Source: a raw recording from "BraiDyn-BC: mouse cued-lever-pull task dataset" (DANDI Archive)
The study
Wide-field calcium imaging of mouse dorsal cortex with behavioural measurements, as water-restricted, head-fixed mice learn over 15 sessions to pull a lever with the right forelimb within 1 s of a tone for water.

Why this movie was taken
One of many recordings, not chosen for its content; training day 1, awake female VG1-GC#122 (VGluT1-Cre::Ai162, 153 days). GCaMP6s in excitatory neurons reports population calcium, not single cells, through intact skull. Left panel: blue-excited fluorescence, fixed contrast. Right panel: blue minus violet dF/F (reduces blood-flow signals; some remain on vessels), against each pixel's 25th percentile in this clip, -7.4% (black) to +30.8% (white), brighter = more active. Olfactory bulbs top, visual cortex bottom, left hemisphere left. 199 frames, 0-59.4 s, about 0.3 s apart, each averaging 9 raw frames, so faster events blur. Motion-corrected by the authors; no bleaching correction by the preparers; spatial scale not recorded. Tones (0.2 s): 3.9 s (missed), 12.4 and 28.4 s (successful pulls). Water: 12.8, 28.6 s. Longest pulls: 12.8-16.5, 28.5-31.6, 57.7-59.4 s; many brief ones between. Main licking: 12.9-16.3, 28.4-30.5 s. Load-sensor movement is highest at 0-2 and 28-32 s, very low at 6-8, 10-12, 22-24, 26-28 and 54-56 s.

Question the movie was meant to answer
How does activity across the dorsal cortex relate to tones, pulls, licking, water and body movement early in training?

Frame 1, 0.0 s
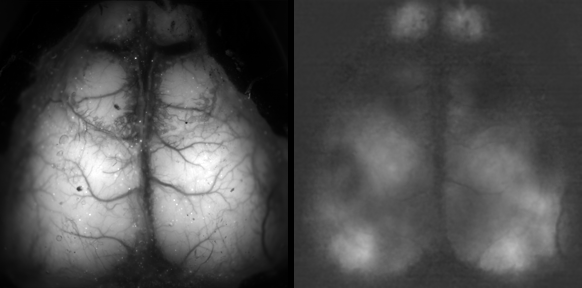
The dorsal cortex of this awake mouse is being read through GCaMP6s in VGluT1 excitatory neurons. When these cells spike, calcium enters and the indicator brightens, so each region reports summed output and dendritic and axonal activity, smoothed by the indicator's decay of around a second. The olfactory bulbs lie in front, then frontal and motor cortex, the limb and trunk somatosensory areas, and visual cortex behind, with auditory cortex at the lateral edge. Surface vessels and the midline sinus absorb light and stand out dark in the raw fluorescence. Forelimb control is largely crossed, so the right-limb pull should draw on left sensorimotor cortex, although licking and whole-body movement often engage both hemispheres. On day 1, the tone probably has little learned meaning, so the test is whether cortex follows sound, action, reward or general movement.

Before any tone, the cortex is already active, in a patchy pattern. Both bulbs and both posterolateral visual regions are well above their own baselines, the parietal-somatosensory areas are moderately raised on both sides, and the right lateral posterior cortex exceeds the left. Frontal cortex is comparatively quiet. The load sensor shows strong movement now, so body-movement feedback and arousal probably contribute; bulb activity may reflect sniffing.

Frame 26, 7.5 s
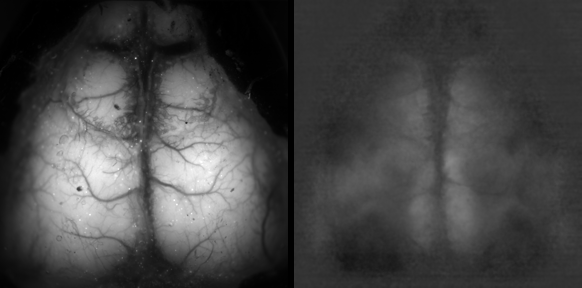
The cortex moves from a movement-linked sensorimotor state, through a broad activation during licking, to a quieter midline pattern. During the early movement, the somatosensory-motor areas of both hemispheres peak at 1.2-1.5 s and then fall to baseline by 3.6 s, fitting body-movement feedback. The posterolateral visual regions stay active, so they are not simply following movement; arousal or visual input could sustain them.

By 5.1 s, 1.2 s after the missed tone, frontal and lateral cortex are active on both sides and right posterolateral visual cortex is strongest. The rise appears only at 4.5 s, together with logged lick contacts (4.5-4.8 s, no pull), and the left lateral area, probably face, is among its first foci. Licking and the movements around it are therefore a likelier driver than the sound itself. A delayed startle or arousal response to the tone remains possible, since one tone cannot establish cause.

As the mouse becomes still, this collapses. Medial frontal and retrosplenial cortex become relatively active, first mainly on the right, then on both sides, while the posterior visual areas drop below baseline. In awake rats, cingulate and retrosplenial cortex are functionally coupled at rest (PMC3220684), so this is probably an internally driven quiet state.

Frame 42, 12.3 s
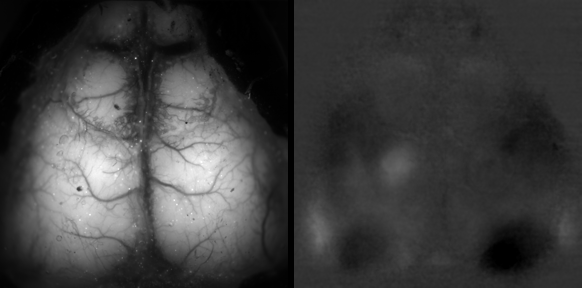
Excitatory cortex switches from quiet to a sensorimotor state and back around a self-paced pull, without any tone. By 8.4 s, as a brief pull is logged (8.3-8.4 s) with no licking, frontal and lateral cortex activate on both sides, clearly more on the left, and the response peaks at 8.7 s. At 9.0 s the activity sharpens into matching medial limb patches, probably hindlimb somatosensory cortex, a left lateral focus, the bulbs and posterior visual areas. The left bias fits crossed control of the pulling right forelimb; the paired limb patches suggest postural movement with sensory feedback. By 9.9 s most of this has gone.

As the mouse stills again, medial frontal and retrosplenial cortex rejoin by 11.4 s, now with a posterolateral arc, while the limb patches and parts of visual cortex stay low. This repeat strengthens the link to a quiet state.

By 12.3 s the midline network has faded, leaving a left limb patch, low visual cortex and raised posterolateral edges. The patch could reflect a small right-limb movement; the edges may include auditory cortex. Both were already present, and stronger, at 12.0 s, before the 12.4 s tone, so the tone did not cause them.

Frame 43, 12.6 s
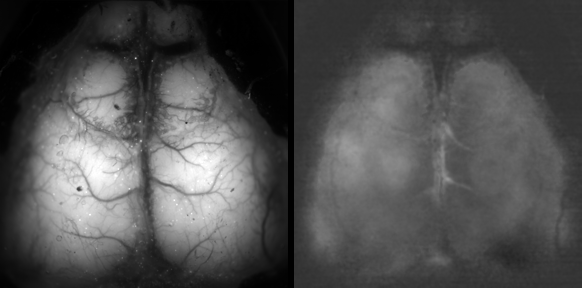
Within about 0.3 s of the tone, excitatory cortex shifts from a single left limb patch to widespread activation, strongest in the left hemisphere. Left frontal-motor cortex and a more lateral somatosensory area, possibly forelimb or face, become new peaks, while the medial limb patch persists within the raised surround. The right hemisphere rises more evenly, and the visual areas recover, though the right one stays lowest.

The left bias fits crossed control of the right forelimb as the mouse starts the successful pull, with motor output and limb feedback probably both contributing. Arousal or postural movement could explain the bilateral part. The posterolateral edges do not gain a distinct focus, so there is no clear auditory-specific response. With the pull and water logged at 12.8 s, this averaged frame cannot cleanly separate tone, movement onset and reward. The bright midline sinus and its tributary veins are probably residual blood or motion signal, not neuronal activity.

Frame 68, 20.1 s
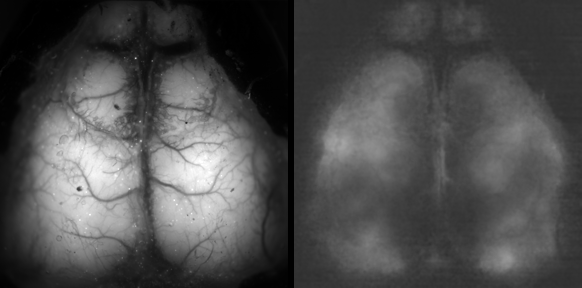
During the rewarded pull, excitatory cortex reaches its strongest activation so far, and the left bias gives way to a nearly symmetric response. By 13.8 s, the paired medial limb patches, probably hindlimb and perhaps trunk somatosensory cortex, dominate, with anterolateral frontal cortex raised and medial frontal cortex lower. This symmetry fits postural bracing and licking better than the right-limb pull alone. Activity has already fallen by 15.0 s although pulling and licking continue, so it does not simply track lever holding. A left posterolateral focus at 13.8-15.0 s may be auditory, but that edge was already raised before the tone, so it is weak evidence for a sound response.

The limb patches outlast visual activity at 16.2 s, then most of cortex drops to or below baseline by 17.7 s, after licking and the pull end. Without another tone or water, compact medial frontal and lateral foci appear on both sides at 18.6-18.9 s. They are followed by a strong, left-weighted activation of frontal, forelimb and face cortex at 19.2-19.8 s, coinciding with licks (19.2-19.5 s) and a brief pull (19.4 s). This resembles the onset of the rewarded trial, so neither tone nor water is needed for that pattern. By 20.1 s it is fading, with both visual areas and the bulbs still raised.

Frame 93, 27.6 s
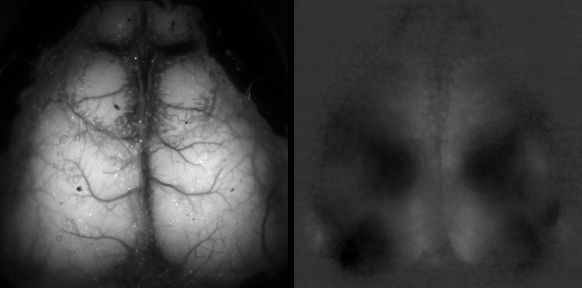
Without tones or water, excitatory cortex moves through several distinct patterns, and the largest accompanies a self-paced pull with licking. The paired medial limb patches and visual areas are active at 21.3 s, shortly after a brief pull and lick (20.6-20.7 s), then nearly all of cortex falls below baseline by 22.5 s as the body becomes still.

From 23.1 s, while the load sensor is still quiet, lateral somatosensory foci, probably whisker or face cortex, rise with medial frontal cortex, first mainly on the left. By 24.0 s, as the mouse starts to pull (24.0-24.5 s) and lick (24.0-24.3 s), they are strong on both sides, and by 24.6 s nearly all of frontal, lateral, limb and visual cortex is active. Early face or whisker movement, or preparation of the pull, could explain the lead; the bright midline vessels are probably residual blood or motion signal. By 25.2 s the response is fading in anterolateral frontal-lateral cortex, strongest on the left, and it has mostly gone by 26.4 s.

At 27.0 s the lateral and medial frontal foci return during stillness with no pull. By 27.6 s medial frontal and retrosplenial cortex are active while limb and visual areas, especially left visual, sink. This third occurrence supports a quiet state, but 22.5 s shows that low movement alone does not guarantee it.

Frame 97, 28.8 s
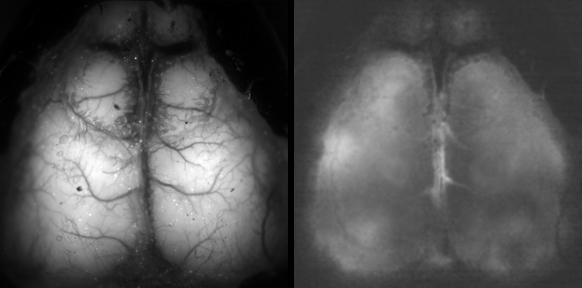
Excitatory cortex goes from a quiet state into widespread activation as the second successful trial begins. At 27.9 s lateral cortex sinks below baseline on both sides while retrosplenial cortex stays raised. By 28.2 s, before the tone, this midline activity is already weakening.

Around the 28.4 s tone the pattern reverses within one frame. Left anterolateral frontal-motor cortex and a left lateral somatosensory focus, probably face or forelimb, lead at 28.5 s and strengthen by 28.8 s, as the right hemisphere and both visual areas also rise. This repeats the left bias of the first trial and of earlier self-paced pulls, supporting a right-limb contribution. But licking also starts at 28.4 s, so orofacial movement and arousal are mixed in, and tone, pull and water cannot be separated. The medial limb patches are not distinct peaks yet. A left posterior focus at 28.5-28.8 s lies within visual cortex, too far back for auditory cortex. The bright midline sinus is probably residual blood or motion signal.

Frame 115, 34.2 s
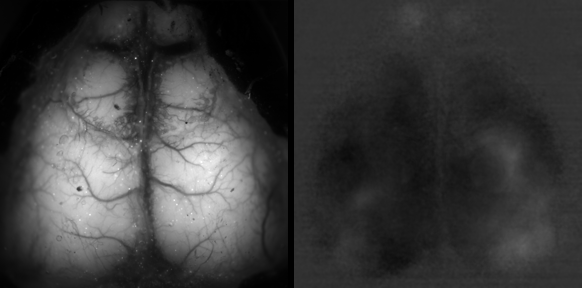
After the second reward, excitatory cortex repeats the first trial's sequence: the left-biased onset gives way by 29.7 s to nearly symmetric activity. The paired medial limb patches, probably hindlimb and trunk cortex, dominate with anterolateral frontal cortex, while medial frontal cortex is lower. By 30.6 s the probable barrel areas have returned to baseline on both sides while the limb patches stay high, so this is selective sensorimotor engagement, not uniform arousal.

The limb patches remain strong at 31.5 s, a second after main licking ends, while the load sensor still shows strong movement. This favours postural bracing and body feedback over licking, although the pull also continues and indicator decay prolongs the signal. After the pull ends at 31.6 s, cortex drops sharply by 32.4 s; the bulbs stay raised, perhaps from sniffing.

By 33.3 s limb and right visual areas are below baseline. A brief pull at 33.4 s is followed only by weak activation at 33.6-33.9 s, in anterolateral cortex on both sides and then right somatosensory cortex, so a short pull need not recruit much of cortex. By 34.2 s most of cortex is below baseline again, sparing weak right lateral somatosensory and posterolateral visual activity. Reduced firing probably explains these troughs, but delayed, incompletely corrected blood flow could deepen them.

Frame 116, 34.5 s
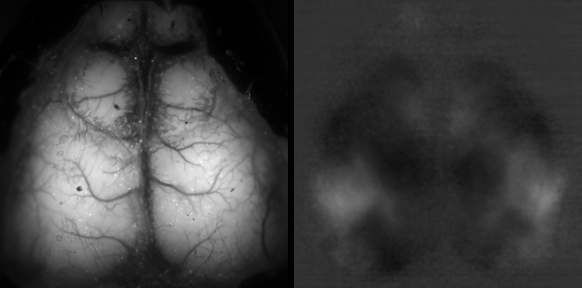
Excitatory cortex leaves the post-reward trough through a selective bilateral response, not a general reawakening. Within one 0.3 s frame, the left posterolateral somatosensory region rises from below baseline to about 9%. On the right, the weak lateral activity strengthens and now peaks farther back and more laterally. Small medial frontal foci appear on both sides, while the medial limb areas, anterolateral cortex and left visual cortex stay low.

The likeliest reading is barrel cortex: whisker-pad stimulation drives the corresponding place in another mouse of this study. The paired medial frontal foci may include whisker motor cortex, which receives dense input from barrel cortex (PMC5196025). The lateral-frontal pairing recalls 24.0 s, but there the lateral foci lay farther forward, nearer face cortex. A new lever pull is logged from 34.7 s, within or just after this frame, so whisker movement or contact around the start of a self-paced pull is plausible, though whiskers are not recorded. The low limb areas argue against another whole-body bracing movement. An unlogged sound or a spontaneous internal event remains possible.

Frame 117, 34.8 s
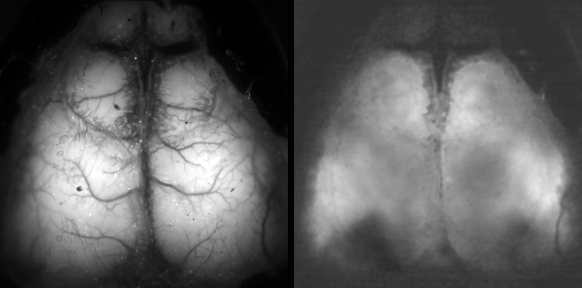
Excitatory cortex turns the selective event at 34.5 s into a near-global activation within one frame, as the mouse begins a self-paced pull (34.7-35.1 s) with a lick at 34.9 s. The same map shows through: the probable barrel areas and medial frontal cortex remain the peaks on both sides, at 20-25%, and both hemispheres now rise around them. The medial limb areas climb well above baseline yet stay relatively weak, most clearly on the right; the bulbs barely change and lateral visual cortex stays near baseline.

The lateral-frontal lead followed by spread fits whisker or facial movement and pull initiation recruiting a broad movement and arousal response, probably through cortical, thalamic and neuromodulatory pathways. No tone or water is logged here, so neither is required. It is far larger than at most other self-paced pulls so far and lacks their left bias, so the pull alone does not set its size. Unlike the post-reward responses, limb areas do not dominate, so bracing is not the best explanation. The uncorrected fluorescence rises by nearly the same amount, so most of this signal is probably neuronal.

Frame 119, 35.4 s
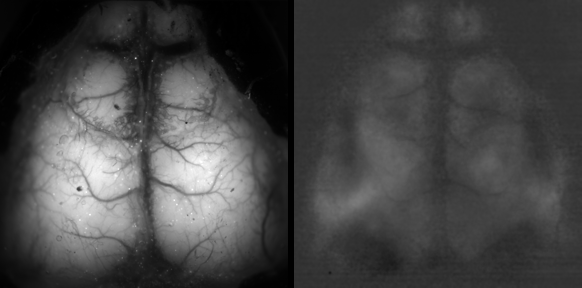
Excitatory cortex loses the broad activation almost as quickly as it gained it, and the balance between areas reverses. At 35.1 s frontal cortex and both lateral regions have already fallen by nearly half, with the right posterolateral focus the most persistent peak and both lateral visual areas at baseline. By 35.4 s most of cortex is near baseline. What remains is a weak left posterolateral band, a fainter right counterpart, and the medial limb and parietal areas on both sides. The right limb patch, the low point at 34.8 s, now exceeds its surround mainly because that surround collapsed. The bulbs are slightly raised.

This fits a brief lateral-frontal event at pull onset giving way to weak body-related activity as the pull ends (35.1 s), perhaps a postural adjustment. The loss is somewhat fast for GCaMP6s, which suggests that firing fell below its usual level rather than simply stopping its rise. The uncorrected fluorescence falls in step, so blood-flow correction did not create the collapse, although a midline vein that brightens at 35.1 s shows some local blood or motion residue.

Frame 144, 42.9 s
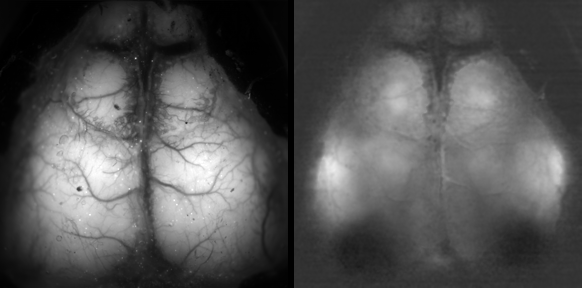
Excitatory cortex swings through its deepest trough yet and then activates at each of three self-paced pulls, with no logged tone or water. At 36.3-36.6 s the trough is deepest laterally, especially on the right, where the 34.8 s event was strongest; much of lateral cortex reaches the bottom of the scale. This fits reduced firing after strong activity. The uncorrected signal falls almost as far, so blood-flow correction is a minor contributor. It also shows that such troughs need not follow reward.

A pull at 37.2-37.5 s with a lick is met by frontal and lateral activation at 37.5 s, more on the left, joined by limb and visual areas at 37.8 s and mostly gone by 39.0 s. At 40.5 s the limb patches become local low points while medial frontal and lateral somatosensory areas rise weakly. With a pull and licks at 41.0-41.5 s, frontal cortex rises first, then the limb patches and anterolateral cortex by 41.7-42.0 s.

By 42.6 s, as the next pull begins (42.8-43.1 s, no lick), paired lateral foci and compact frontal foci jump to 20-27%, and they still dominate at 42.9 s while lateral visual areas sink. This closely repeats 24.0 s. The lateral foci lie farther forward than at 34.5 s, so anterior barrel, face or secondary somatosensory cortex is likelier than the posterior whisker field.

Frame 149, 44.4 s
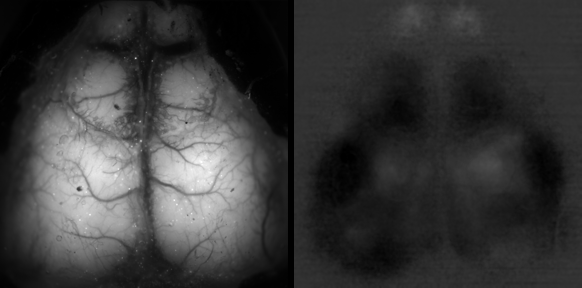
Excitatory cortex passes activity from the lateral-frontal network to the limb areas, then sinks into a trough that mirrors the starting pattern. By 43.2 s, as the brief pull ends (43.1 s), the lateral and compact frontal foci fade as the paired medial limb patches become peaks, the left extending toward probable forelimb cortex. These persist through 43.8 s while the former foci become low points, with a weak anterolateral band, perhaps face-related, outlasting them.

By 44.4 s the lateral somatosensory and frontal areas are well below baseline, while the limb patches are only weakly visible and the bulbs remain raised, possibly from sniffing. This repeats the 34.5-36.6 s sequence, which also accompanied a short pull, so pull initiation with facial or whisker movement, followed by postural feedback, is plausible; the load sensor shows clear movement at 42-44 s.

The matching trough suggests reduced firing where activity was strongest. Incompletely corrected blood flow could add to it, but the uncorrected fluorescence falls similarly, so its share is probably small.

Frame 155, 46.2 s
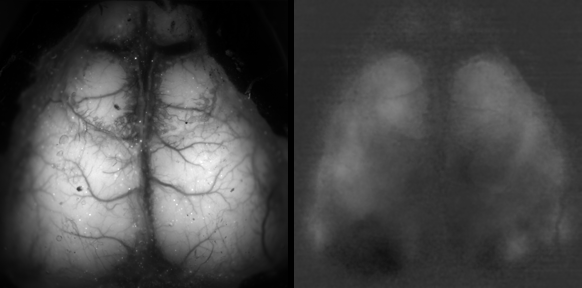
Excitatory cortex leaves the trough through two frontal-lateral activations about 1 s apart, each with a self-paced pull and again without a logged tone or water. The first builds from 44.7 s around a pull at 44.8-45.1 s and a lick at 44.9 s. By 45.0 s medial frontal cortex and a left posterolateral parietal focus are raised, and by 45.3 s activity spans frontal, lateral and limb areas. The midline sinus and its tributaries flare at 45.0 s, as they do at most pulls and licks, so this vessel signal probably follows movement through blood or motion. The activation has largely gone by 45.6 s.

At 45.9 s right barrel and medial frontal cortex are low, yet by 46.2 s, as another pull starts (46.3 s), frontal cortex and the lateral bands rise on both sides while medial limb areas stay low. It resembles the earlier frontal-lateral events at pull onset, so movement initiation, with whisker or facial movement, fits better than bracing; whiskers and face were not recorded.

Visual cortex is uneven: a small right posterolateral focus appears by 45.9 s and persists, while the left remains low. Left-eye input or local spontaneous activity could explain it.

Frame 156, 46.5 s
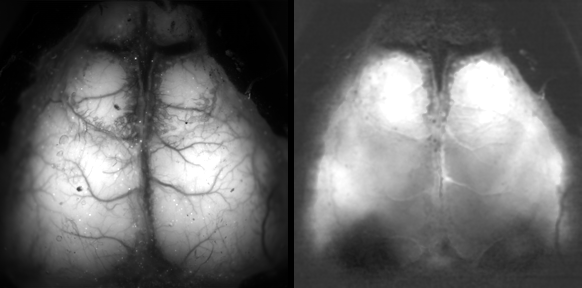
Excitatory cortex turns the weak frontal-lateral activation at 46.2 s into a very large, bilateral event within one frame, at the onset of a self-paced pull (46.3-46.8 s). Frontal motor cortex reaches the top of the dF/F scale on both sides, so its true peak is somewhat higher, and the lateral somatosensory bands, probably barrel and face cortex, rise almost as far. The medial limb and parietal areas climb less, to about 20%. Both lateral visual areas stay low, the left below baseline, and the bulbs do not join in.

The peaks grow from areas already active, and the uncorrected fluorescence rises at least as much there. A mainly neuronal burst is therefore likely, though bright midline tributaries and sharp vessel edges indicate some blood or motion residue. The pull, with facial or whisker movement, is the obvious trigger, but the pull is short and the response is several times larger than at most earlier ones. An abnormally synchronous discharge could do this: interictal-like events in some other GCaMP6 lines are bilateral, largest in anterolateral cortex and often absent from visual cortex (PMC5604087). This movie cannot separate them.

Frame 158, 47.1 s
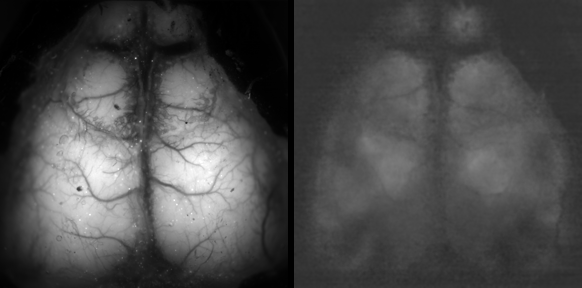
Excitatory cortex drops out of the very large frontal-lateral event almost as fast as it entered, leaving activity mainly in the limb areas. Frontal motor cortex loses about half its signal by 46.8 s, as the pull ends, while the medial limb patches hold up far better. By 47.1 s these patches are the main peaks on both sides, the left extending forward and laterally toward probable forelimb cortex. Frontal cortex stays slightly raised, the visual areas recover toward baseline, and the bulbs brighten, more on the right, perhaps from sniffing.

This repeats the handoffs after 34.8 and 42.9 s, each around a short pull, so a movement-initiation then postural-feedback sequence is plausible, again without tone or water. An abnormal discharge is not excluded, since a brief, large event would fit that too. The fall is somewhat fast for GCaMP6s, but the uncorrected fluorescence falls just as quickly. Blood-flow or motion residue, visible on the midline vessels that fade with it, therefore explains at most a small part.

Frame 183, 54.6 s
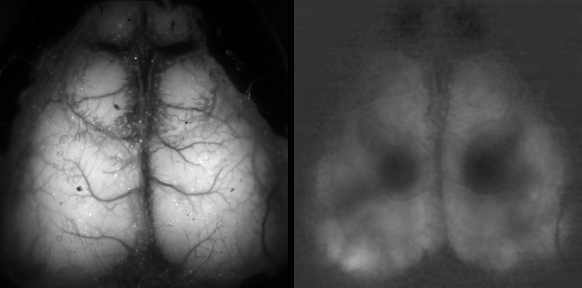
Excitatory cortex falls into another deep trough after its largest event, recovers through pull-linked sensorimotor and visual activity, then returns to a quiet state. At 48.0-48.3 s lateral somatosensory and lateral frontal areas reach the scale's floor, more extensively on the left by 48.3 s, while a left posterolateral visual focus is active, so suppression is regional. The trough is shallower and less extensive than at 36.3 s, although the preceding event was larger. Post-burst inhibition and delayed, under-corrected blood flow could both contribute. By 48.3 s it spares parts of medial frontal cortex, so it does not simply mirror the 46.5 s peak.

A lick (49.0 s) and brief pull (49.2 s) bring strong activity at 48.9-49.5 s in limb, lateral and visual areas on both sides, with left forelimb-face cortex clearly dominant, as expected for the right limb. Limb and visual foci persist at 52.2 s between pulls as left barrel and frontal areas sink. A pull at 52.6-52.8 s then renews frontal, face and limb activity at 52.8 s, which weakens by 53.4 s. The midline sinus flares with the pulls and licks, probably as residual blood or motion signal.

At 54.6 s, during stillness, both limb patches become sharp low points while medial frontal and retrosplenial cortex rise. This fourth recurrence strengthens the quiet-state link, although visual cortex, especially left, is now raised, so low visual activity is not essential to it.

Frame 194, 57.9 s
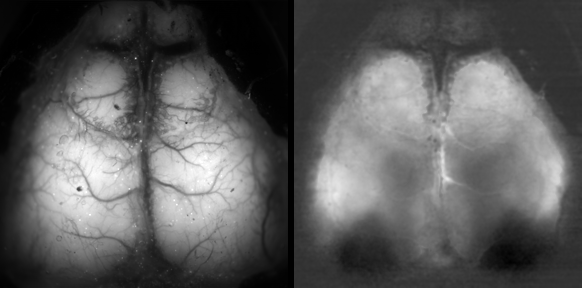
Excitatory cortex passes from stillness through a left-weighted, pull-linked activation into another very large frontal-lateral event. During stillness, the probable barrel areas rise on both sides at 55.2 s beside still-active midline cortex, then fade by 55.8 s as the low limb areas extend toward forelimb cortex. That pattern reverses by 56.4 s as the mouse licks (56.0-56.4 s) and pulls (56.2-56.5 s), with frontal and somatosensory activity stronger on the left, fitting right-limb movement. By 57.3 s right posterior cortex is below baseline while left and anterolateral frontal cortex remain slightly raised.

A long pull begins at 57.7 s without tone or water. Frontal cortex and the lateral bands start rising at 57.6 s, with the left barrel area ahead, and by 57.9 s they surge on both sides, at about 20%, while limb areas lag and both visual areas drop below baseline. A modest left lead fits the right forelimb, but the strong bilateral response without limb-patch dominance means that right-limb control alone is a poor explanation. The close resemblance to 46.5 s favours a recurring pull-onset event with whisker-facial movement or arousal; abnormal synchrony remains possible. The midline vessels flare at 56.4 and 57.9 s, but cortical fluorescence before blood-flow correction rises equally, so these activations are probably mainly neuronal.

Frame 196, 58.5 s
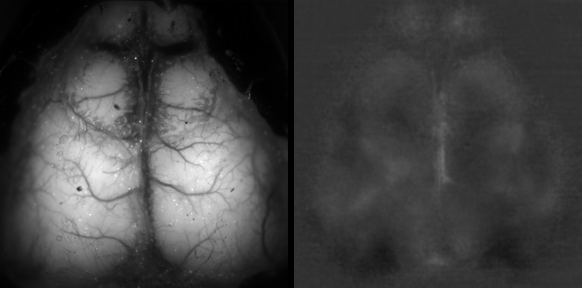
Excitatory cortex loses this very large frontal-lateral event within about 0.6 s, although the lever pull continues, so this activity follows pull onset and does not track holding the lever. By 58.2 s frontal cortex and the lateral bands have already lost about half their signal on both sides, and by 58.5 s most of cortex is near baseline. What remains is faint: on the left, a band from probable forelimb cortex through the limb area to posterolateral parietal cortex, and on the right, a small lateral somatosensory patch. The bulbs are slightly raised.

The left band could be right-limb feedback during the pull, but the handoff to paired limb patches seen after 46.5 s is much weaker here, and the right medial limb area stays low. Both visual areas recover toward baseline, consistent with release from brief suppression. The collapse is again fast for GCaMP6s, but it is just as fast in the uncorrected fluorescence; the sinus stays bright after cortex fades, so its blood or motion residue follows a different time course.

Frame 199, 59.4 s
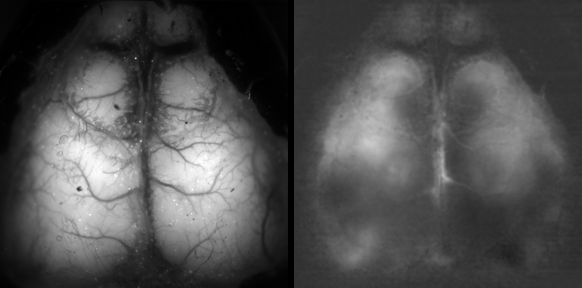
Left sensorimotor cortex now leads a new activation during the continuing pull, one of the clearest signs here of crossed right-forelimb involvement. At 58.8 s, while frontal, lateral and visual areas sink below baseline, a focus in probable left forelimb cortex stands out, trailing toward the medial limb area, with only a faint right counterpart. This strengthens the limb-feedback reading of the weak band at 58.5 s. The focus reaches 17% by 59.1 s, and by 59.4 s anterolateral frontal and lateral cortex are active on both sides, still stronger on the left, while medial frontal cortex stays low.

With no tone or water, renewed pulling effort or limb adjustment probably drives the left focus. A lick logged at 59.2 s makes orofacial movement a good candidate for the later bilateral spread. A left posterolateral visual focus also appears while right visual cortex stays low, perhaps from visual input or arousal. The bright sinus and its tributaries indicate blood or motion residue.

Across this day-1 clip, cortex follows movement, especially pull and lick onsets, and behavioural state more clearly than the tone itself.

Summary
Excitatory neurons across the dorsal cortex fire in regional coalitions that re-form within about a second, and GCaMP6s reports their summed calcium. At 0.0 s, with strong body movement, the bulbs, parietal-somatosensory and posterolateral visual areas were active. In stillness, medial frontal and retrosplenial cortex rose while limb areas sank (about 7.5, 11.4, 27.6 and 54.6 s). Both successful trials began with widespread, left-weighted sensorimotor activation (12.6, 28.5-28.8 s), became nearly symmetric with paired limb patches dominant (13.8, 29.7 s), and ended in troughs (17.7, 33.3-34.2 s). Self-paced pulls without tone or water also activated frontal and somatosensory cortex (8.4, 19.5, 24.6, 37.5, 42.9, 49.2, 56.4 s), often more on the left, with very large bilateral frontal-lateral events at 34.8, 46.5 and 57.9 s. Several passed activity to limb areas, then troughs (35.4-36.6, 43.2-44.4, 47.1-48.3 s). Left forelimb cortex led late in the last pull (58.8-59.4 s). The midline sinus flared at most pulls and licks, a blood or motion signal, but uncorrected cortical fluorescence rose similarly in the largest frontal-lateral events, so these were probably mainly neuronal.

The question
Largely for movement, not for the tone. Almost every large activation came within about 0.5 s of a logged pull or lick. Across 2 s bins, limb-area activity rose with the load sensor (rank correlation 0.85), and midline activity relative to limb activity fell with it (-0.82). Left bias appeared at trial onsets (12.6, 28.8 s), at several self-paced pulls (8.7, 19.5, 49.2 s) and late in the last pull (59.4 s), fitting crossed control, but activity did not track lever holding (15.0, 58.5 s). Self-paced pulls produced onset patterns like those of rewarded trials, so neither tone nor water was needed. No clear auditory-specific tone response appeared, and the broad activation after the missed tone (5.1 s) began with licking. Within the two rewarded trials, tone, pull, licking and water were too close to separate. One day-1 clip cannot show learning.

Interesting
1. Very large, brief frontal-lateral events (34.8, 46.5, 57.9 s) began with pulls but far exceeded the response to most other pulls, with low visual cortex. They could be pull initiation with vigorous whisking, or abnormal synchrony. Another day's recording of this mouse has near-identical events, some about 1 s from any logged pull or lick, while two other mice's day-1 clips have none as large. Interictal-like events in some GCaMP6 lines are bilateral, largest in anterolateral cortex and often absent from visual cortex, but were rare with this kind of driver (PMC5604087). The events are certain; their cause is not. Test with face video, pupil and electrophysiology, unaveraged frames and a GFP control.

2. Activity passed from lateral-frontal to limb areas, then a trough (34.5-36.6, 42.9-44.4, 46.5-48.3 s), each time around a short pull. This could be movement initiation, then postural feedback, then reduced firing. Confidence is moderate for the order, low for the mechanism; it was weak after 57.9 s. Test by aligning many pulls to whisker and body video, with electrophysiology during troughs.

3. Midline cortex was opposed to limb cortex in stillness. This could be an internally driven state with reduced body input. The pattern recurred four times and follows the load sensor, so confidence is moderate, but stillness did not guarantee it (22.5 s). Test against movement, pupil and sleep-state measures across sessions.

